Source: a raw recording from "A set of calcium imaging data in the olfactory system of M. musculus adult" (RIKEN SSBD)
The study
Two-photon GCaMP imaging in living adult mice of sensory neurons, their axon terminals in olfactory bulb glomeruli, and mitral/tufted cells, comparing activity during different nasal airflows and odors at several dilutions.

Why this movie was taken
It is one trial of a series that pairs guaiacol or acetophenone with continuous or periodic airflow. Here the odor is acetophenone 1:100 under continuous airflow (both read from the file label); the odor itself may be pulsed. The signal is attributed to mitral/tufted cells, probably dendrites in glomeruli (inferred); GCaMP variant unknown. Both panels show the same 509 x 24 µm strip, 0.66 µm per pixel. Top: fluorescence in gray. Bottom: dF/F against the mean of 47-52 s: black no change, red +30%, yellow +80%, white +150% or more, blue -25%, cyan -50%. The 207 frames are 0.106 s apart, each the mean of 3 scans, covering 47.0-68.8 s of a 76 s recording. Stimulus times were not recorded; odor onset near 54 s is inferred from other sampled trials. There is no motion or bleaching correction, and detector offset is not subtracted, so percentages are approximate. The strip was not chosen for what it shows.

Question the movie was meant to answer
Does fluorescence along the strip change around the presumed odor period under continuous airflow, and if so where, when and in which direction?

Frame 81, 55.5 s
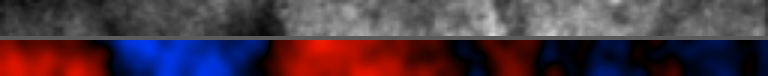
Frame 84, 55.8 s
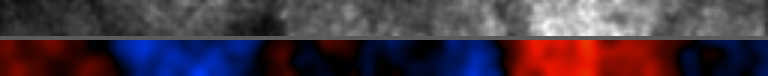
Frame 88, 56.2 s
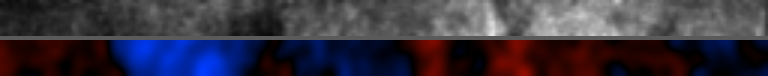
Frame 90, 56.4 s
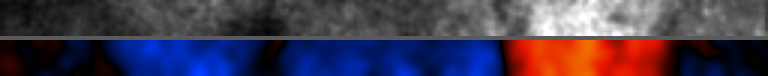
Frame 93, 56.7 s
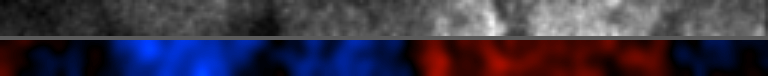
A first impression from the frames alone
Two adjacent glomeruli alternate at about 0.6 s per cycle although airflow is labelled continuous. Seen: mitral/tufted calcium in the two territories swaps repeatedly (56.7 v 56.9, 58.5 v 58.9, 59.2 v 59.4, 59.8 v 60.0 s), and no such rhythm appears before 54.6 s or after about 61.6 s. From the notes: the period matches the artificial sniff cycle of this series, guaiacol under continuous flow shows the same period, and the same pair is near opposite phase under pulsed airflow without odor. Inference: pulsed odor supplies the beat, and a fixed property of the two channels (latency, sign or local wiring) sets the phase. A mechanical and a chemical drive giving the same phase relation would suggest that the relation belongs to the pair and not to the odor.

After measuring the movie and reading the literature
Two neighbouring smell units brighten in turn
In the smell centre of one mouse's brain, two neighbouring units brightened in turn every 0.6 s in ten of ten cycles while an odor was on, although the airflow was labelled continuous; the odor was probably pulsed, but how the two units come to be out of step is untested.

Cause first: it is untested. The data contain no odor, pressure or breathing trace, no imaging of sensory terminals and no receptor block.

The alternation itself is seen. A narrow glomerular territory (G3) and the brighter one to its right (G4) are anticorrelated in 10 of 10 successive 0.6 s windows of this movie. From 56 to 60.6 s both follow a 0.60 s rhythm, with amplitudes of 24% and 22% and a phase difference of 180±2 deg. Phase is uniform within each territory and flips at the border; image motion at this period is about 0.03 pixel. Averaging three scans per frame cannot create this.

It repeats in 4 of 4 other movies, apparently of the same field: 10, 10, 9 and 8 of ten windows. It is absent outside the odor window in 3 of 3 continuous-airflow movies. The pair is at 184-186±7 deg with guaiacol, 161-163±3 deg with air pulses alone and 203-204±2 deg with air pulses plus acetophenone. Of 15 pairs of territories, this one has the second most conserved phase. Adding acetophenone to air pulses nevertheless shifts it by about 70 ms in 2 of 2 movies, so it is not fixed.

The beat is best explained by about ten stimulus pulses, most probably of odor, because it is exactly periodic, starts and stops with the response, and spreads over different territories for each odor. A pressure component from valves is not excluded.

G4's calcium falls below baseline at odor onset in 3 of 3 continuous trials; in the 2 periodic trials the fall is not clear. I first read G4 as suppressed afresh by each pulse, since its next trough is missing once pulses stop (59% against 17±4% in this movie). A further test did not decide: steady suppression plus late excitation fits equally well in all three trials. Except in the first two cycles, G4's troughs under acetophenone in this movie stay above baseline. G4 precedes G3 in only 1 of 3 trials, so order of onset says nothing about wiring. Inhibition within the bulb and reduced sensory input (PMC8059884) both remain.

The nearest paper I opened is PMC9145232: mitral/tufted cells follow odor pulses and inhibition shapes this. Phasic suppression by odor or clean air is also known (PMC6597857). What is left is one pair alternating under several drives. The probable source, Iwata et al. 2017, could not be read; the file label suggests that these trials are plotted there.

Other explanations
1. Steady suppression of G4 plus late excitation by each pulse, i.e. a latency difference (about 0.4). For: fits as well as pulse-by-pulse suppression in 3 of 3 continuous trials and predicts the withheld end of movie 82 about equally (error 14.0 against 14.9). Against: nothing decisive. Late excitation with no suppression at all is disfavoured (about 0.05): G4 falls below baseline at onset in 3 of 3 and is never excited by guaiacol.
2. Suppressed sensory input to G4 (about 0.35 as site). For: PMC8059884 reports suppressed calcium nearly always accompanied by reduced glutamate signal. Against: clean-air pulses give a similar phase, so odor-receptor pharmacology alone is insufficient.
3. Fixed property of the pair such as reciprocal wiring (about 0.15). For: of 15 pairs over seven condition-trials, G3-G4 has the second most conserved phase (resultant 0.962; G0-G2 0.966; others 0.08-0.85). Against: it shifts by about 40 deg (70 ms) when acetophenone is added to air pulses, in 2 of 2 movies (161-163±3 to 203-204±2 deg). My earlier argument that G4 falls before G3 rises is withdrawn: 1 of 3.
4. Residual pulsed airflow or valve pressure (about 0.1). For: G3 responds equally to air pulses with and without acetophenone (27-30%). Against: quiet baseline, odor-specific pattern, G5.
5. Respiration or intrinsic oscillator (under 0.03): exact period and abrupt stop.
6. Motion, focus, averaging or display (under 0.01): a check.

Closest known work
NEAREST OPENED: PMC9145232 (passages). Mitral/tufted cells follow odor pulses at 2-20 Hz with compensated airflow; blocking inhibition strongly modulates this. Same: pulsed-odor following in the same cell class. Differs: electrophysiology, no neighbouring glomeruli imaged together. Left as new: one pair seen alternating, near opposite phase for two odors and air pulses, with a 40 deg shift when acetophenone is added to air.
PMC6597857 (opened, passages): inhalation-linked phasic suppression of mitral/tufted calcium with odor or clean air. Differs: slow artificial inhalation, cell level, no paired alternation.
PMC8059884 (opened, passages): diverse glutamate and calcium dynamics; suppression usually accompanied by reduced glutamate; supports rival 2.
PMC8578712 (opened, passages): excited and suppressed glomeruli side by side; suppression persists under presynaptic GABA-B block.
PMC6397952 (opened, passages): cells selective for concentration increments or decrements.
PMC3027679 (opened, passages): in rat, continuous clean airflow gives no slow rhythm; agrees with the quiet baseline.
PMC8127944 (opened, passages): glomerular mitral/tufted calcium follows plume fluctuations.
Iwata et al. 2017: probable source, not opened; content unknown.

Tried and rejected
Motion: too small. Repeated or saturated frames: none or negligible. Rhythm outside odor in continuous trials: none, while the same fit finds it before odor in the periodic trials. Exactly fixed phase: rejected by the 40 deg shift.
Withdrawn after checking: 'each pulse suppresses G4' at 0.85 (now 0.5, since tonic suppression plus late excitation fits equally) and 'G4 falls before G3 rises' (1 of 3). The positive-only fit that I first used against late excitation lacked a steady term, so it was an unfair test for guaiacol, where G4 is below baseline throughout; in those two trials its withheld-end error was even smaller (6.2 and 5.3 against 8.6 and 9.3 for the free fit).
Two scripts stopped on errors (18; 37 after its first parts) and were rerun (23, 38). The last two searches were refused.

